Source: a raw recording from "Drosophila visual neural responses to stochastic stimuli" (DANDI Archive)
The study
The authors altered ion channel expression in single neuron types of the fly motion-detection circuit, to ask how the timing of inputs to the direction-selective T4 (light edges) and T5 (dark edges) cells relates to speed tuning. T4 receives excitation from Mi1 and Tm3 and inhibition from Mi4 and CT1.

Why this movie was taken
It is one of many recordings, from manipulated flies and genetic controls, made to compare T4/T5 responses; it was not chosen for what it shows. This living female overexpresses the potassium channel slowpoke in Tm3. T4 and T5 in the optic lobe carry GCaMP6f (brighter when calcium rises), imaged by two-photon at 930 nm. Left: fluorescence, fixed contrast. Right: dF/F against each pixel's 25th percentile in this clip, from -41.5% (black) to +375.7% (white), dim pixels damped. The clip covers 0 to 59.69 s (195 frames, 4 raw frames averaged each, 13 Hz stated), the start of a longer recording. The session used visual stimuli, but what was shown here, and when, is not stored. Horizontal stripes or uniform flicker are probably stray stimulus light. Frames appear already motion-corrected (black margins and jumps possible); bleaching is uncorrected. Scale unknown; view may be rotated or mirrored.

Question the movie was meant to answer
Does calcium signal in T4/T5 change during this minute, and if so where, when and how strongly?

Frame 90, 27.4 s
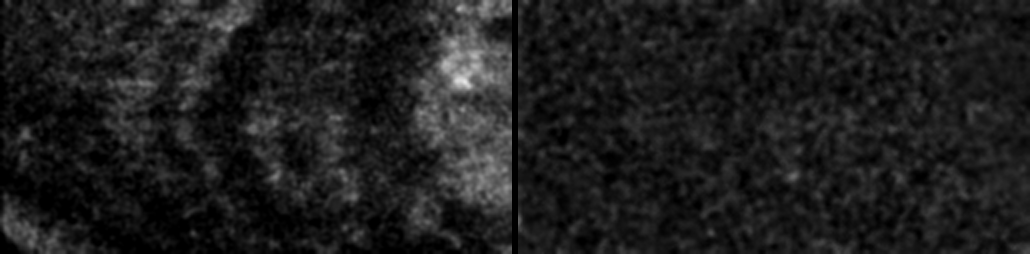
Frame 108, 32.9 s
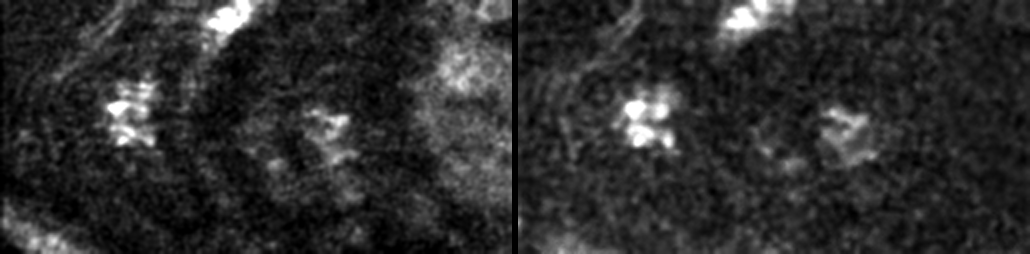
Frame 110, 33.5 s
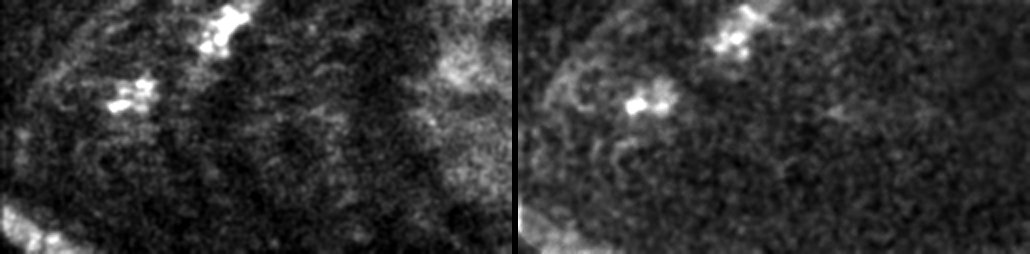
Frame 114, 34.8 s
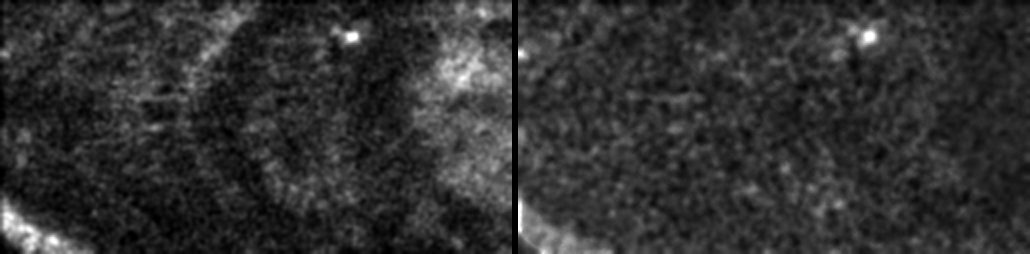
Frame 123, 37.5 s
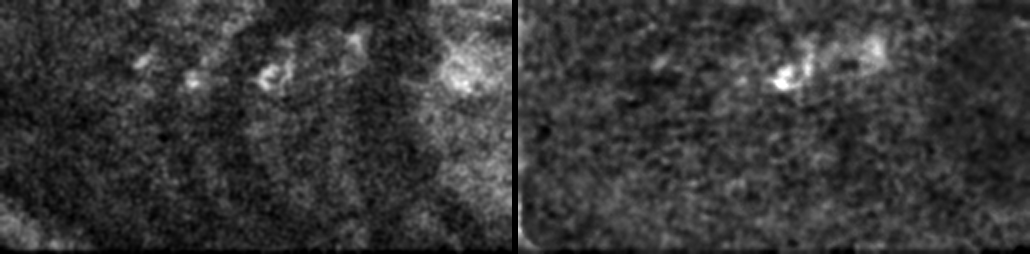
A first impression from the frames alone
Calcium appears in sequence from arbors to neurites to possible somata over more than one second. Seen: arbors peak at about 32.9 s, a continuous fibre path from the arc past the far-side row into the outer curved fibres stands out at 33.8 s, and the lower-edge cluster peaks around 34.2-34.5 s. A shorter version recurs at 8.6-8.9 and 57.5-58.2 s. Inference: calcium or depolarization may spread toward the cell bodies, or large compartments may simply fill and clear slowly. The order could also come from different cells driven in sequence, or from a focus change.

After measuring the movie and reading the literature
Arbors, fibres, somata light sequentially; probably a sweep
In all three light-linked events of this movie, nerve branches light up before thin connecting fibres and probable cell bodies; the likeliest reason is a light edge recruiting different cells in turn, with cell bodies fading slowly, but no single cell could be followed, so a short delay inside each cell remains untested.

The test that would decide this, timing along one traced cell at full speed, cannot be run here: frames are averages of four, labelling is dense, and no cell can be followed to its soma. What follows is timing that is seen, and a cause that is inferred.

The sequence is real. In 3 of 3 light-linked events in this movie, first arbors brighten before curved fibres and a lower-edge cluster. T4 and T5 cell bodies lie in the cortex beside the lobula plate, so the cluster is probably somata. In the cleanest event, arbors begin at frame 106.3 and somata half-rise at 108.3, a lag of 0.6 s. Only the peaks differ by more than a second (1.8 s). Somata also fade later, near frame 115 against 109-113 for arbors. Averaging and a single plane could blur ties, not make a six-frame order.

My best reading is that different cells are recruited in turn by a moving light edge, and that somata clear slowly. Onset is graded smoothly within arbor structures. Events start on a stray-light ramp whose clock is shared by 4 of 5 other movies. In both movies where arbors and somata could be timed, the arbor order reverses between two light sweeps. The optic lobe is retinotopic, so an edge should do this. A slow filter of about 1.2 s on summed arbor signal reproduces the soma trace (r 0.977), though it pools different cells.

Several measurements pull the other way. Over 7 light sweeps in 3 flies, first arbors lead first somata in 5, tie in 2, and somata never clearly lead. Somata start before later arbors in only 1 of 3 events here. Fibres fit a simple delay of one or two frames slightly better than a slow filter, and the left fibre lags the knee in all three events. The row and arc are swept in opposite directions at once, and the row never reverses in this movie, which one edge on one map does not explain. So a short lag inside each cell, under about 0.6 s, remains open. Travel lasting over a second is unlikely but not excluded. Soma timing in events 1 and 3 is weakened by frame shifts.

The source paper could not be opened. The nearest paper opened, PMC5582866, covers edge responses and retinotopy; only fibre and soma timing is left as new.

A by-product: somata answered dark sweeps weakly or not at all in 2 of 3 flies although arbors responded; the third was mixed. T5 somata may simply lie outside these planes.

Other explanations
A. Travel of calcium along each cell taking over 1 s and making the whole order: about 7%. For: arbors lead in 5 of 7 sweeps; fibres fit a lag of 1-2 frames; fibre_left is late. Against: somata and fibre knee half-rise within 0.3 frame in 3 of 3 main events; ties in 2 of 7 sweeps; arbor gradients and reversals.
B. Recruitment plus a real within-cell lag under about 0.6 s: untested, compatible with everything; may be part of the best explanation.
C. Slow filling and clearing of somata: supported as a fit (r 0.977; half-decay 115) but from pooled cells; it does not explain arbor gradients. Included in the best explanation.
D. Focus change or motion: about 5%. Event 2 has shifts <=0.4 px and the right neuropil is up about 5-15%, part of it stray light. Axial motion was not directly measured. Motion contaminates events 1 and 3.
E. Stray light: about 1%; explains the plateau of about +95 units, not local transients after subtraction.
F. Full-field brightening with latency differences or other multi-part stimulus: about 12%; fits the opposite row and arc sweeps, but less easily the reversals.

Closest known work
Nearest: PMC5582866 (passages opened): optic lobe columnar and retinotopic; T4 ON and T5 OFF, tested with ON and OFF edges. Same: an edge should recruit columns in turn. Left as new: only the timing of fibres and somata relative to arbors.
PMC5047565 (passages opened): GCaMP5 of T4/T5 terminals, lobula plate as topographic map. Differs: gratings, terminals only.
PMC6338461 (passages opened): T4 and T5 cell bodies lie in the lobula plate cortex. Anatomy only.
PMC8891015 (passages opened): T4 somatic recordings and passive dendrite-to-soma model. Voltage, no calcium sequence.
PMC13643278 (passages opened): channel distribution in T4/T5 and modelled spread to terminal and soma. No somatic calcium imaging in the passages read.
PMC6917495 (abstract only): whole-cell T5 recordings.

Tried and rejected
Raw dF/F in fibres: stray light makes a false plateau. Late half-rises of soma_A and soma_B in events 1 and 3 (33.5 for soma_A; 193.2, 192.7): on frames of vertical shift and black margin. Withdrawn from my first version: that reversal along the soma band rules out arbor-to-soma travel (it shows recruitment order only), and that all fibres lead the middle arc (fibre_left 108.85 and lowfibre 111.25 do not lead arc_mid 108.79). rec_15982558 frame 113 misregistered by 174 px. rec_15982290: shifts of 4-6 px, unusable.

